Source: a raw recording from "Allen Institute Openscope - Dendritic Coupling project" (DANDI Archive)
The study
The authors image two depths of mouse visual cortex at once, apical dendrites and the cell bodies below, to ask whether their coupling depends on how well visual input matches predictions. Mice were habituated to Gabor-patch sequences and natural movies; later sessions violated the patterns.

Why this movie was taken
One recording of many, from a session without violations. Awake head-fixed female mouse 698808 (Rbp4-Cre;Camk2a-tTA;Ai93, 87 days), free to run on a wheel; lateromedial visual area. Two-photon GCaMP6f in layer 5 pyramidal neurons; brighter means higher calcium. Left: nominal 24 µm, aimed at apical dendrites. Right: nominal 350 µm, aimed at cell bodies. Bright cells can ghost at the same spot in the other panel (crosstalk). Blank screen 0 to 9.8 s, then regular sequences to 50.1 s (four 0.3 s Gabor images, 0.3 s blank, every 1.5 s). Running was mostly 38 to 48 cm/s, slower at about 10 to 12.5 s (25), 32.5 to 40 s (18 to 28) and the last 2.5 s (21). Recorded at 9.5 Hz, three raw frames averaged (about 0.31 s per frame), motion-corrected and denoised by the authors. Contrast is fixed but separate, much narrower on the left, so panel brightness cannot be compared. Excerpt of a longer session; scale not recorded; orientation uncertain.

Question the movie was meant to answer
Which structures at each depth change in brightness, when, and is there any relation between the panels, to the stimulus or to running?

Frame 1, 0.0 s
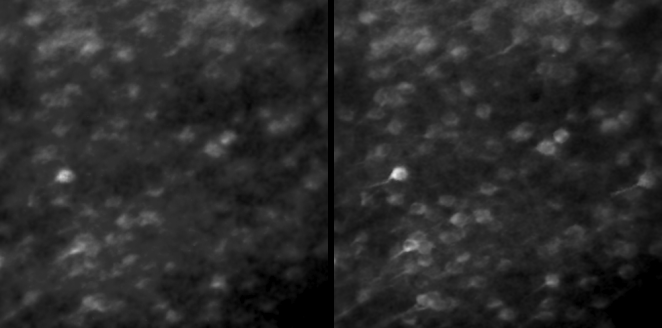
Layer 5 pyramidal neurons integrate two streams of input. Feedforward and local signals arrive mostly on basal and proximal dendrites, while feedback and contextual signals reach the apical tuft near the brain surface. Spikes can travel back up the trunk and tuft calcium spikes can drive bursts, so the two ends may be coupled or act separately. GCaMP6f reports the resulting calcium, rising in tens of milliseconds and decaying over several hundred, so it shows bursts better than single spikes. Regular Gabor sequences will later test whether a predictable input recruits cell bodies, tufts or both.

For now the screen is blank and the mouse is running fast, a state that in mouse visual cortex often raises activity without a stimulus. Deep cell bodies are mostly dim, some with darker centres where the indicator is kept out of the nucleus. A few are bright, one with a tapering process, probably its apical trunk, running obliquely in the plane; similar processes share its direction. One frame cannot separate high calcium from high expression.

The shallow plane shows blurred, soma-sized shapes at matching positions, including the brightest cell and a close pair. These are most likely crosstalk ghosts, so they are not evidence of tuft activity.

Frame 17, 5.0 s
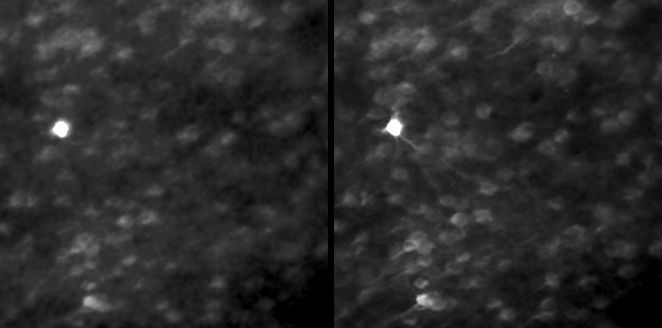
Layer 5 cell bodies are firing sparsely and in turn, with no visual pattern on the screen and the mouse running fast throughout. The cell that was brightest at the start fades within about a second, so its brightness was largely calcium rather than high expression. Other somata then flare at different times: one member of the close pair without its neighbour, a few scattered cells, then a strong event in a deep cell at about 4.1 s that has mostly decayed by 5.0 s.

By then another soma, dim less than a second earlier, has become the brightest, probably after a burst. Calcium also lights several of its processes, the longest running across the common trunk direction, so perhaps a basal dendrite. Steady running may raise excitability, but it cannot by itself time these separate events.

Each large flare has a soma-shaped match at the same spot and time in the shallow plane. That strengthens the crosstalk reading; no independent tuft event is evident.

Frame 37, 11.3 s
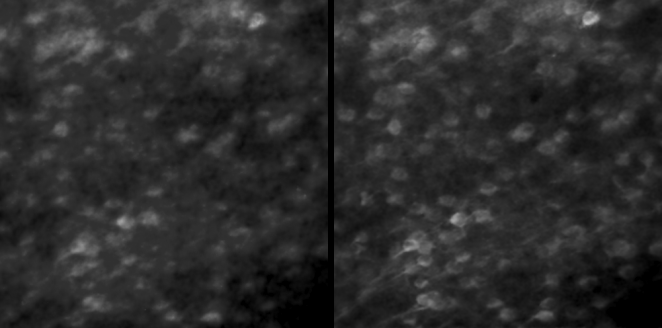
Layer 5 cells keep taking turns, and the first Gabor sequence, from 9.8 s, brings no visible population-wide response. The cell that was brightest at 5.0 s loses most of its calcium by 7.3 s. Its thin processes fade first, as expected where membrane area is large for the volume, though saturation hides the soma's early decay. It fires again around 8.8 to 9.1 s, still on the blank screen, and is dim by 10.4 s.

Also at 9.1 s, a winding process brightens beside a soma that barely changes. It could be a dendrite of an out-of-plane neuron carrying backpropagating spikes, or a local dendritic event; it has no clear match in the shallow plane.

An edge soma is already rising in the frame that contains the onset, saturates by 10.1 s and then fades. With 0.3 s frames, a response to the first Gabor cannot be told from a burst that started just before it. Another soma flares by 11.3 s, as the second sequence begins. Running slowed at nearly the same time, so neither can be assigned as the cause. Soma-shaped ghosts still accompany the large flares, with no separate tuft event evident.

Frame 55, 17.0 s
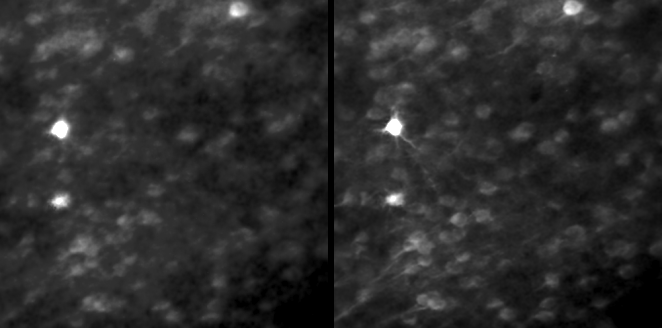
Layer 5 shows a small shared rise early in the second sequence, then returns to sparse, staggered bursts. At 11.7 s, about 0.3 s after that onset and while running is slow, several scattered somata brighten together and the diffuse signal between them rises slightly. A visual response fits, as does the change of state, but no similar joint rise follows the next three onsets.

One of these somata saturates by 12.0 s and is mostly clear by 13.2 s, while a curved process near it brightens at 12.6 s. A cell near the edge peaks at 12.6 to 12.9 s and decays. The plane is then quiet, with no large flare at 14.2 or 15.1 s although fast running has resumed. Neither the pattern nor running therefore seems sufficient to fire these cells.

By 16.1 s a soma at the field's edge saturates; by 17.0 s it is decaying, as two others flare together. The stronger fills several dendrites with calcium, probably from spikes backpropagating during a burst. It may be the cell from 5.0 s, given its similar process crossing the trunk direction. Shared input or chance could explain the pairing.

The shallow plane copies these somata but barely their thin dendrites, as weak crosstalk would; no independent tuft event is evident.

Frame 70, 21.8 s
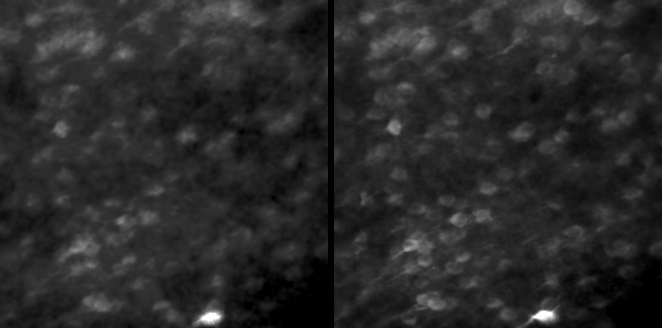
Layer 5 cells return to a quiet baseline and then a new cell bursts, while the pattern repeats and fast running continues. The two somata active together at 17.0 s soon diverge. The weaker has lost most of its calcium by 18.0 s, whereas the stronger stays saturated, then declines over about four seconds, its dendrites fading first. That outlasts GCaMP6f's usual decay after a few spikes, so the cell probably kept firing, and a slight rebrightening at 20.2 s may be another small volley. Their pairing was therefore brief, with no sign of lasting coupling.

From 18.6 to 20.2 s no new large flare appears. Near the field's edge, two small deep structures brighten at 20.8 s and fade by 21.8 s, with no clear shallow match, perhaps because their crosstalk is too weak. Another edge soma, dim at 21.1 s, rises by 21.4 s and is saturated by 21.8 s, with calcium in short processes along the trunk direction. Its burst starts before the sequence onset at 21.8 s, so that onset did not trigger it. The shallow plane again shows its soma-shaped ghost.

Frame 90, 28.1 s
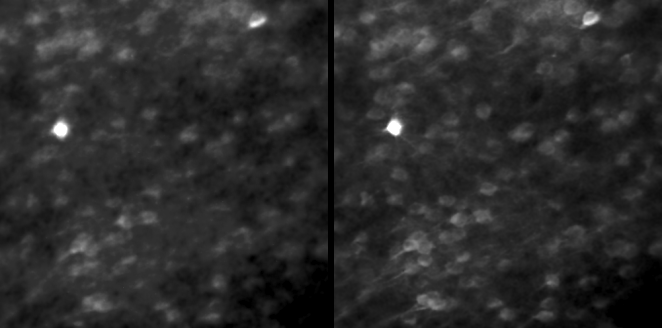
One layer 5 cell now fires in repeated bursts while its neighbours keep taking turns. This soma is only moderately bright at 21.8 s, saturates by 23.0 s, partly clears, and saturates again at 24.3, 25.5 and 28.1 s. A thin process crossing the trunk direction lights with it, so it is probably the cell from 5.0 and 17.0 s. Each refill needs new spikes, since GCaMP6f calcium would otherwise keep falling. The intervals between bursts vary from about 1.2 to 2.6 s, and the cell is bright at 24.0 s but dim at nearly the same phase at 27.1 s, so strict locking to the 1.5 s cycle looks unlikely. Intrinsic burstiness or recurrent input could explain it.

The edge soma from 21.8 s loses most of its calcium within a second, then flares again by 24.3 s. Other cells flare briefly at 24.9 and 25.8 s, and another soma is rising steeply at 28.1 s. Running stays fast throughout, so it does not explain the separate timings. The larger somatic flares have simultaneous shallow ghosts; no independent tuft event is evident.

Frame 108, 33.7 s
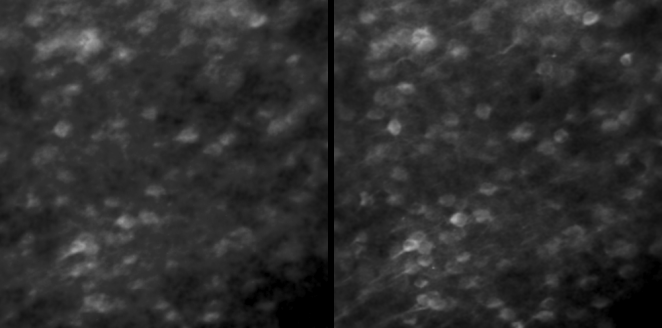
Layer 5 firing passes from a run of strong bursts to a phase without saturated somata, about when running slows at 32.5 s. The repeatedly bursting cell partly clears by 29.0 s, refills by 29.9 s, dips, saturates again from 30.9 to 31.5 s and is dim by 32.8 s. It is bright at 29.9 s but dim at nearly the same sequence phase at 32.8 s, further weakening strict locking. The soma that was rising at 28.1 s saturates at 28.4 s and peaks again at 31.5 s, so it also fires more than one volley.

By 30.6 s another soma nearly saturates together with its thick proximal process along the trunk direction, probably as spikes invade its apical trunk; both lose most of the signal within about a second. After the slowdown, a small soma flares briefly at 32.8 s, and a soma in a crowded group and a few others brighten modestly at 33.7 s. Reduced arousal or locomotor drive could have quieted the strong bursts, but one transition cannot separate that from normal turnover.

The shallow plane copies the somata and even that proximal process. A very slight diffuse shallow brightening from about 31 s has little deep counterpart; superficial activity or small tissue movement could cause it.

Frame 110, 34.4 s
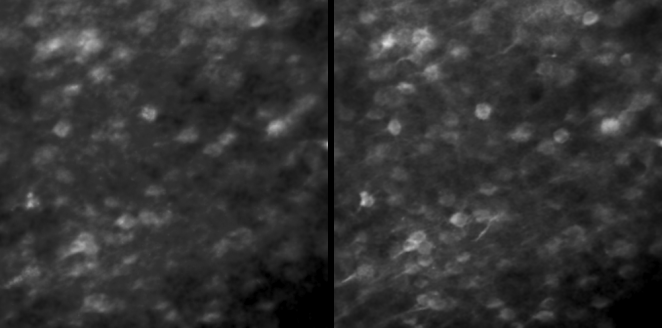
Layer 5 now shows the largest shared rise so far, although running is still slow. Within about 0.3 s of the sequence onset near 33.8 s, the diffuse signal between the somata climbs across the deep plane, about three times the rise at 11.7 s, and is still high at 34.4 s. It probably sums calcium in many out-of-focus dendrites and axons, so much of the local population joined.

Individual cells follow in a stagger. A bright soma in the crowded group peaks at 34.0 s and has partly cleared by 34.4 s, as a neighbour in the group flares. An isolated round soma rises abruptly between those moments, while two cells toward opposite sides of the field climb more gradually. A structure cut by the field's border, silent until now, also brightens.

Shared visual drive fits the timing, and the slowdown may have changed how the network responds. Earlier onsets gave no such event, so the pattern alone did not cause it. The fine texture of quiet areas barely changes, which makes a large focus shift unlikely.

The shallow plane brightens in the same frames by no more than crosstalk would predict. A thin process beside a dim pair of somata brightens from 34.0 s with no clear shallow match; it may belong to an out-of-plane neuron.

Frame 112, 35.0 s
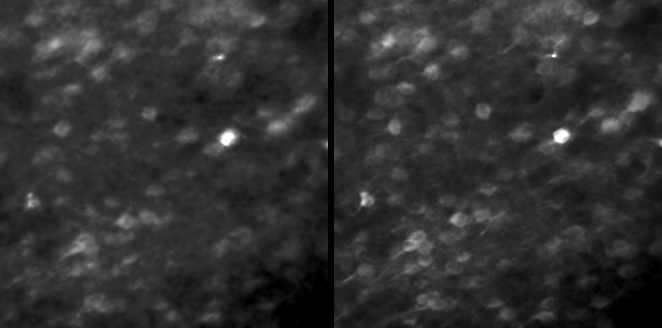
Strong bursting returns in layer 5 while running is still slow, which weakens the earlier idea that slowing suppressed it. The diffuse rise from 34.0 s partly subsides, so its shared drive was brief. A soma that is a dim ring at 34.4 s, its nucleus excluding the indicator, brightens sharply by 34.7 s and saturates by 35.0 s. A climb over about 0.6 s suggests several spikes adding calcium faster than the cell clears it. The rise falls around the third and fourth Gabors, but one event cannot show locking.

Other cells are replaced rather than held active together: the bright crowded-group soma, the isolated round soma and the thin process beside the dim pair all fade. The structure cut by the field's border peaks at 34.7 s and partly clears. By 35.0 s an edge soma has brightened further, and a small soma shows a thin process along the trunk direction.

A compact spot with a short process flares from 34.7 s, probably a dendrite crossing the plane. Its shallow match is simultaneous and sits at the same position, so crosstalk remains likelier than a tuft event, though its origin is less certain than for the somata.

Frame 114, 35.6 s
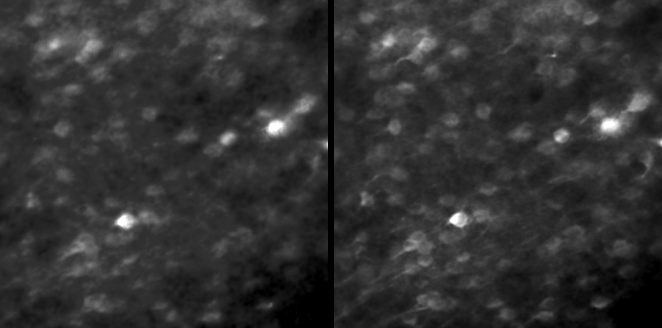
Layer 5 cells burst around a sequence onset at about 35.3 s, some for the second sequence running, while running stays slow. The soma that saturated at 35.0 s loses much of its calcium by 35.6 s, so its burst was brief. A second soma is already rising at 35.3 s and is near saturation by 35.6 s, whereas a third stays at its earlier level at 35.3 s and then jumps within one frame, the abrupt rise expected of a burst.

The later jump fits a visual response; the earlier rise may have begun before the Gabor appeared. The second soma also rose just after the 33.8 s onset, and so did the structure cut by the field's border, which brightens again by 35.6 s. The other cells from that onset stay quiet. Some cells may therefore follow the sequence start while others do not, though two repeats are few.

A curved process near the field's edge and another beside an upper soma brighten by 35.6 s, probably dendrites carrying spike-related calcium. The compact spot fades in both planes together. The shallow plane mirrors both new somatic bursts, so crosstalk still suffices.

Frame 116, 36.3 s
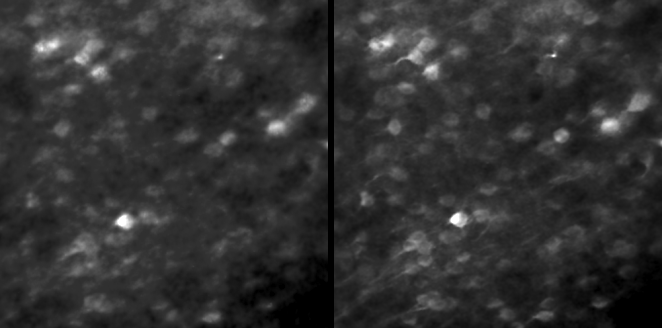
Layer 5 activity shifts to a cluster of neighbouring cells during the later Gabors of this sequence, while running stays slow. By 35.9 s one cluster soma brightens with a curved process joined to it. This is probably the process beside an upper soma noted at 35.6 s, and their joint rise favours a dendrite of that cell carrying spike-related calcium. An adjacent soma in the cluster also climbs, and a third stays dim until 36.3 s, then jumps within one frame, as expected from a burst. Shared local input could recruit them, but the stagger leaves independent firing possible.

Of the two cells that were strongest at 35.6 s, one is already losing calcium while the other stays saturated, so probably fired longer; clipping could hide an early decline.

The compact spot flares again in both planes together, and the new somatic flares have shallow matches, whereas the curved process is scarcely copied. Crosstalk remains sufficient, with no independent tuft event evident.

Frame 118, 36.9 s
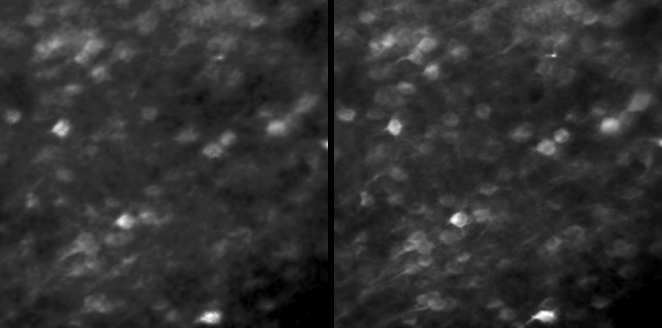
Layer 5 cells hand activity on again, and the cluster's joint firing proves brief. Two of its somata and the curved dendrite lose calcium by 36.6 s, while the soma that jumped last holds its level until then and fades by 36.9 s. This order suggests overlapping short volleys rather than a sustained shared drive. The cell saturated since 35.6 s is now declining too, so its firing has probably slackened.

An edge soma bursts within one frame by 36.6 s and remains near saturation, with a short tapering process filled with calcium. Another soma climbs through 36.6 and 36.9 s, as if adding spikes. Both start before the next sequence at about 36.8 s, so its onset cannot have triggered them. Two more somata appear only at 36.9 s, one beside a fading neighbour. The structure cut by the field's border also turns upward at 36.9 s, the third onset in a row that it has followed. Repetition makes a visual response likelier for that structure than for cells that rise once.

Running stays slow, and each new soma has a simultaneous shallow match, so crosstalk still suffices.

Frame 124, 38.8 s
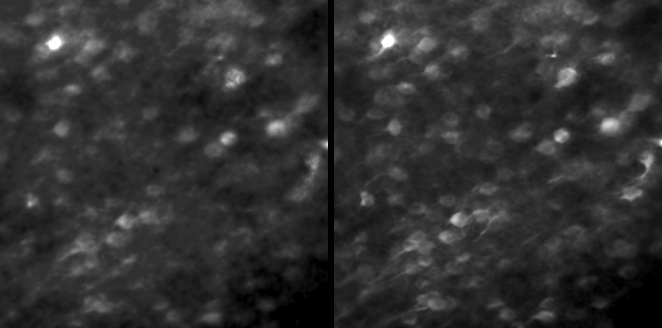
Layer 5 now follows the sequence more clearly, while running stays slow. After the 36.8 s onset a group of cells is bright by 37.2 to 37.5 s, and after the 38.3 s onset another group joins by 38.8 s. Two structures belong to both. The one cut by the field's border peaks at 37.2 and 38.5 s. An upper-cluster soma, which first flared at 34.4 s, bursts strongly at 37.5 s, drops, and saturates by 38.8 s with calcium in a tapering process. Each rise starts within about 0.4 s of an onset. Diffuse signal also swells with each sequence, so shared visual drive is the likeliest cause.

Other cells keep their own timing. The edge soma from 36.6 s loses much of its calcium by 37.5 s. One member of the close pair jumps to saturation at 37.8 s, late in the sequence, as it did at 34.7 to 35.0 s, while its neighbour dims. A larger soma, a curved edge process and a soma near it brighten only at 38.8 s.

Thin dendrites that light beside the fading lower pair are barely copied in the shallow plane. The curved process is copied, but blurred and simultaneous, so crosstalk remains likelier than tuft activity.

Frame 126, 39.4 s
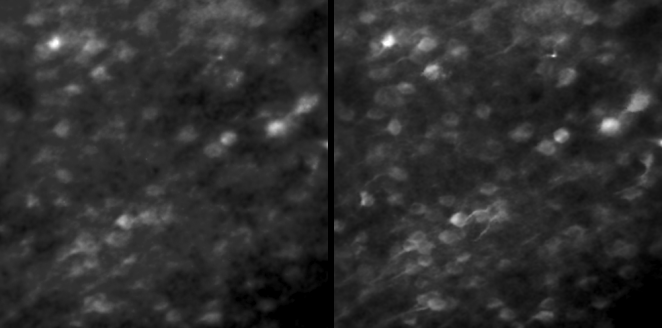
Layer 5 cells that fired together soon after the sequence onset now separate, while running stays slow. The curved edge process and the soma near it lose calcium in parallel within about 0.6 s, so their joint event was short and could reflect one shared volley or a common cell. The upper-cluster soma clears more slowly, in keeping with a larger calcium load, though clipping hides its early decline.

Other cells replace them late in the sequence. One soma climbs steadily from 38.8 s beside a neighbour that stays bright, and another rises to a peak at 39.4 s. The latter also flared late in sequences at 34.7 and 36.6 s, which suggests preference for later Gabors, though the repeats are few. The compact spot peaks at 39.1 s, again in mid-sequence, but its shallow match is now much fainter for a similar deep flare, so the ghosts are not a fixed fraction.

Beside the lower pair, the winding process peaks at 39.1 s and partly fades while the adjacent soma barely changes, so it probably belongs to another neuron or carries a local dendritic event. It appears only as a faint blur in the shallow plane, while the somata are copied simultaneously; crosstalk still suffices.

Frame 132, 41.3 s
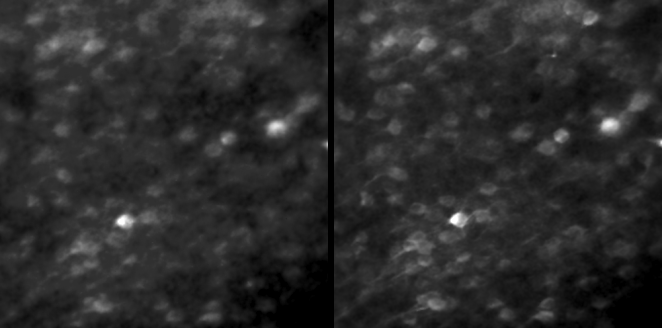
Layer 5 answers one more sequence onset and then quietens as fast running resumes near 40 s. Just after the onset at about 39.8 s, the upper-cluster soma regains calcium and fills its tapering process by 40.0 s, as a neighbour brightens and the structure cut by the field's border rises. The soma has now followed three onsets in a row and the border structure five, so a visual response is likely for both. By 41.3 s, about when the next sequence begins, the soma has faded and the diffuse signal raised since 34.0 s is back near its earlier level. The shared activity thus spans the slow-running period, which suggests a state effect, though one episode cannot prove it.

Other cells follow separate timings: an edge cell rises from 40.0 s and peaks around 40.3 s, while one of two adjacent bright somata bursts again by 40.7 s.

The winding process beside the lower pair fades by 40.0 s. Its adjacent soma then bursts at 41.3 s without relighting it, strengthening the view that it belongs to another neuron. That burst is probably too early for a response to the new sequence. The somatic flares keep simultaneous shallow matches, so crosstalk suffices.

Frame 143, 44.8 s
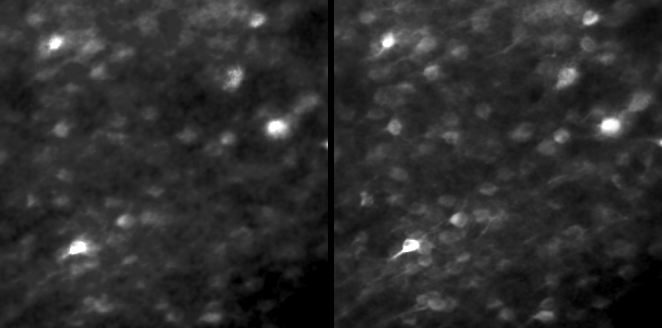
Layer 5 cells pass from scattered volleys into near-simultaneous strong bursts by 44.8 s, about half a second after the 44.3 s sequence onset. A lower crowded-group soma saturates with its tapering process, and the upper-cluster soma and a larger soma flare, all dim at 44.1 s and rising by 44.4 s. The structure cut by the field's border rises with them. The upper and larger somata also flared together at 38.8 s, the same delay after an earlier onset, so shared visual drive is likely. Running is now fast, so this does not require slow running. The border and upper structures gave no clear response to the 41.3 or 42.8 s onsets, so it is unreliable.

Before that, a different set follows the 42.8 s onset: an edge soma and the lower-pair soma nearly saturate by 43.2 s. The latter had peaked at a similar delay at 41.6 s, but does not join at 44.8 s. The cell near the edge that had dimmed by 42.6 s refills from 43.2 s. An upper edge soma flares by 44.1 s, before the onset.

Thin processes beside the lower pair brighten at 44.8 s as its brighter soma declines, so probably belong to other neurons. They are barely copied in the shallow plane, whereas the somatic flares are; crosstalk still suffices.

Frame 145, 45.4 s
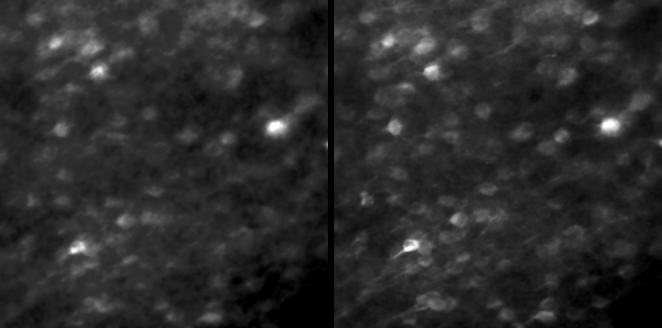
The layer 5 cells that burst together at 44.8 s now clear calcium while others replace them, so the joint event was a brief volley. The larger soma dims slightly by 45.1 s and has lost most of its signal by 45.4 s, and the upper-cluster soma declines over the same frames. The lower crowded-group soma clears more slowly, with its nucleus and tapering process still outlined. The cell near the edge stays near saturation, so it is probably still firing, though clipping could hide an early decline.

Meanwhile another upper soma climbs through both frames, as if adding spikes, and a close neighbour and a smaller soma at the side brighten by 45.4 s. These rises fall during the third and fourth Gabors. The climbing soma also flared late in earlier sequences, at 34.7, 36.6 and 39.4 s, so it may prefer later images. It skips most sequences, however, and its companions have no such record, so independent bursting remains possible. Running stays fast and does not explain the exchange.

The shallow plane repeats these somatic rises and falls in the same frames, so crosstalk still suffices.

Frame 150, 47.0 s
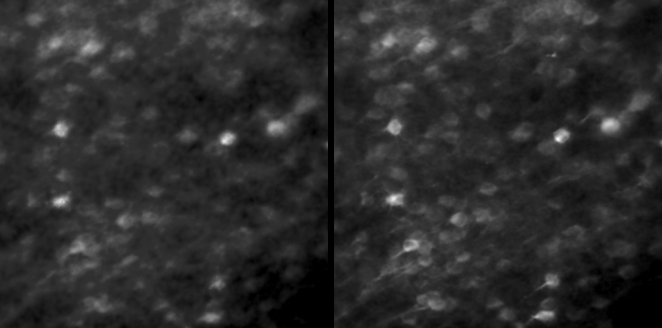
Layer 5 cells pass through a quieter phase, then a new set bursts late in the sequence. After the next onset, about 45.8 s, the cells that fired together at 44.8 s do not burst again by 46.3 s; the upper-cluster soma and the structure cut by the field's border regain only a little calcium. The joint volley was therefore not a reliable response to the repeated pattern. The lower crowded-group soma and the cell near the edge lose calcium slowly, so both have probably reduced their firing. The soma that climbed until 45.4 s fades within about 0.6 s, and another near the top flares at 45.7 s, around the onset.

One soma then jumps by 46.7 s and a different one by 47.0 s, as a lower soma climbs more gradually. The first belongs to the close pair and also rose late in sequences at 34.7 and 37.8 s, which favours a response to later images over independent bursting for that cell.

The compact spot flares again at 46.7 s, in mid-sequence, now with almost no shallow match, perhaps because its ghost has fallen below the denoised background. The new somatic bursts are copied simultaneously, so crosstalk still suffices for them.

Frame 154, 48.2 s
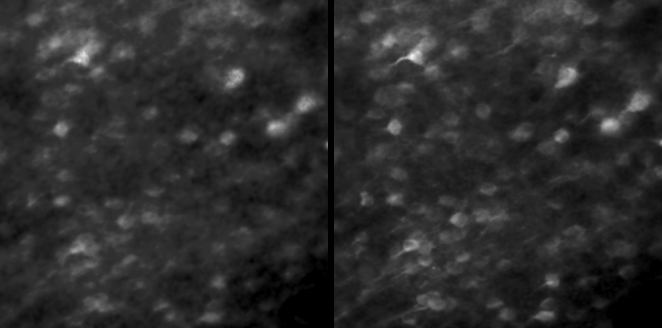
Layer 5 again rises with a sequence, after the 47.3 s onset, as running slows from about 47.6 s. The structure cut by the field's border nearly doubles by 47.6 s, the upper-cluster soma and the diffuse signal rise with it, and then cells with longer delays follow. The somata that rose around 47.0 s peak at 47.0 to 47.3 s and lose calcium, so their volleys began before the onset.

In the upper cluster, a curved dendrite brightens by 47.6 s while its soma is still faint; by 47.9 s both are bright, and the soma is still bright at 48.2 s as the dendrite fades. A thin process can show a few spikes sooner because its small volume fills faster, or dendritic input may come first. It is probably the cell from 35.9 s, where soma and dendrite rose together, so the lead is not a constant feature. That cell also brightened about 0.7 s after onset at 35.9 and 37.5 s, which suggests a mid-sequence response, though it is absent in most sequences between.

An edge soma climbs through 48.2 s, while a larger soma, faint at 47.9 s, jumps by 48.2 s. The shallow plane copies these somata simultaneously and the curved dendrite only faintly, so crosstalk still suffices.

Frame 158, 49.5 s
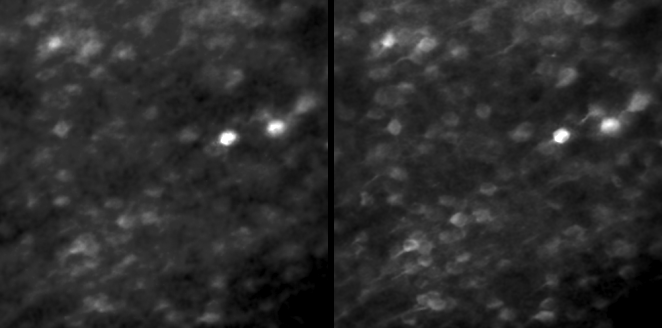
Layer 5 cells hand over again around the sequence onset at about 48.8 s, while running stays slow. The soma that had jumped by 48.2 s peaks at 48.5 s and then loses most of its calcium, so its volley ended before the new Gabors. The upper-cluster cell and its curved dendrite fade and do not reflare at the matching delay after this onset, which weakens the suggested mid-sequence response. Their neighbour, the upper-cluster soma that has followed many onsets, climbs from 49.2 s, whereas the structure cut by the field's border keeps fading, so even the most regular responders miss sequences.

Near the field's edge, one soma adds calcium from 49.2 s and peaks by 49.5 s, when a short process beside it also lights. A soma of the close pair holds a moderate level until 49.2 s and then saturates within one frame, probably in a burst. It also rose 0.6 to 1 s into sequences at 34.7, 37.8, 41.9 and 46.7 s, so a preference for the later Gabors is plausible, though it skips others.

A thin process near a barely changing soma brightens from 48.9 s, without a clear shallow match. The somatic flares are copied simultaneously, so crosstalk still suffices.

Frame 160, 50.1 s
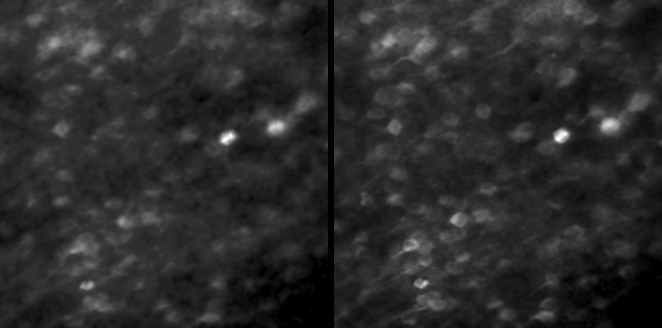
Layer 5 cells end the excerpt with one set of short bursts clearing while a new cell starts. The edge soma loses calcium slowly from 49.8 s as the short process beside it dims. The close-pair soma that jumped at 49.5 s stays saturated at 49.8 s and only then begins to decline, so it probably fired longer, though clipping hides its peak. The upper-cluster soma fades too, and so does the thin process near the unchanging soma.

A small lower soma, dim at 49.8 s, jumps by 50.1 s, with its darker nucleus still outlined. This falls around the fourth Gabor or the following blank, so a late-image response or independent bursting remains possible. Running stays slow.

The new burst has a simultaneous shallow match. Across the excerpt, firing is sparse and mostly unrelated to the pattern until 33.8 s; after that, several structures favour particular moments of the sequence, without responding every time. Crosstalk leaves tuft–soma coupling unresolved rather than absent.

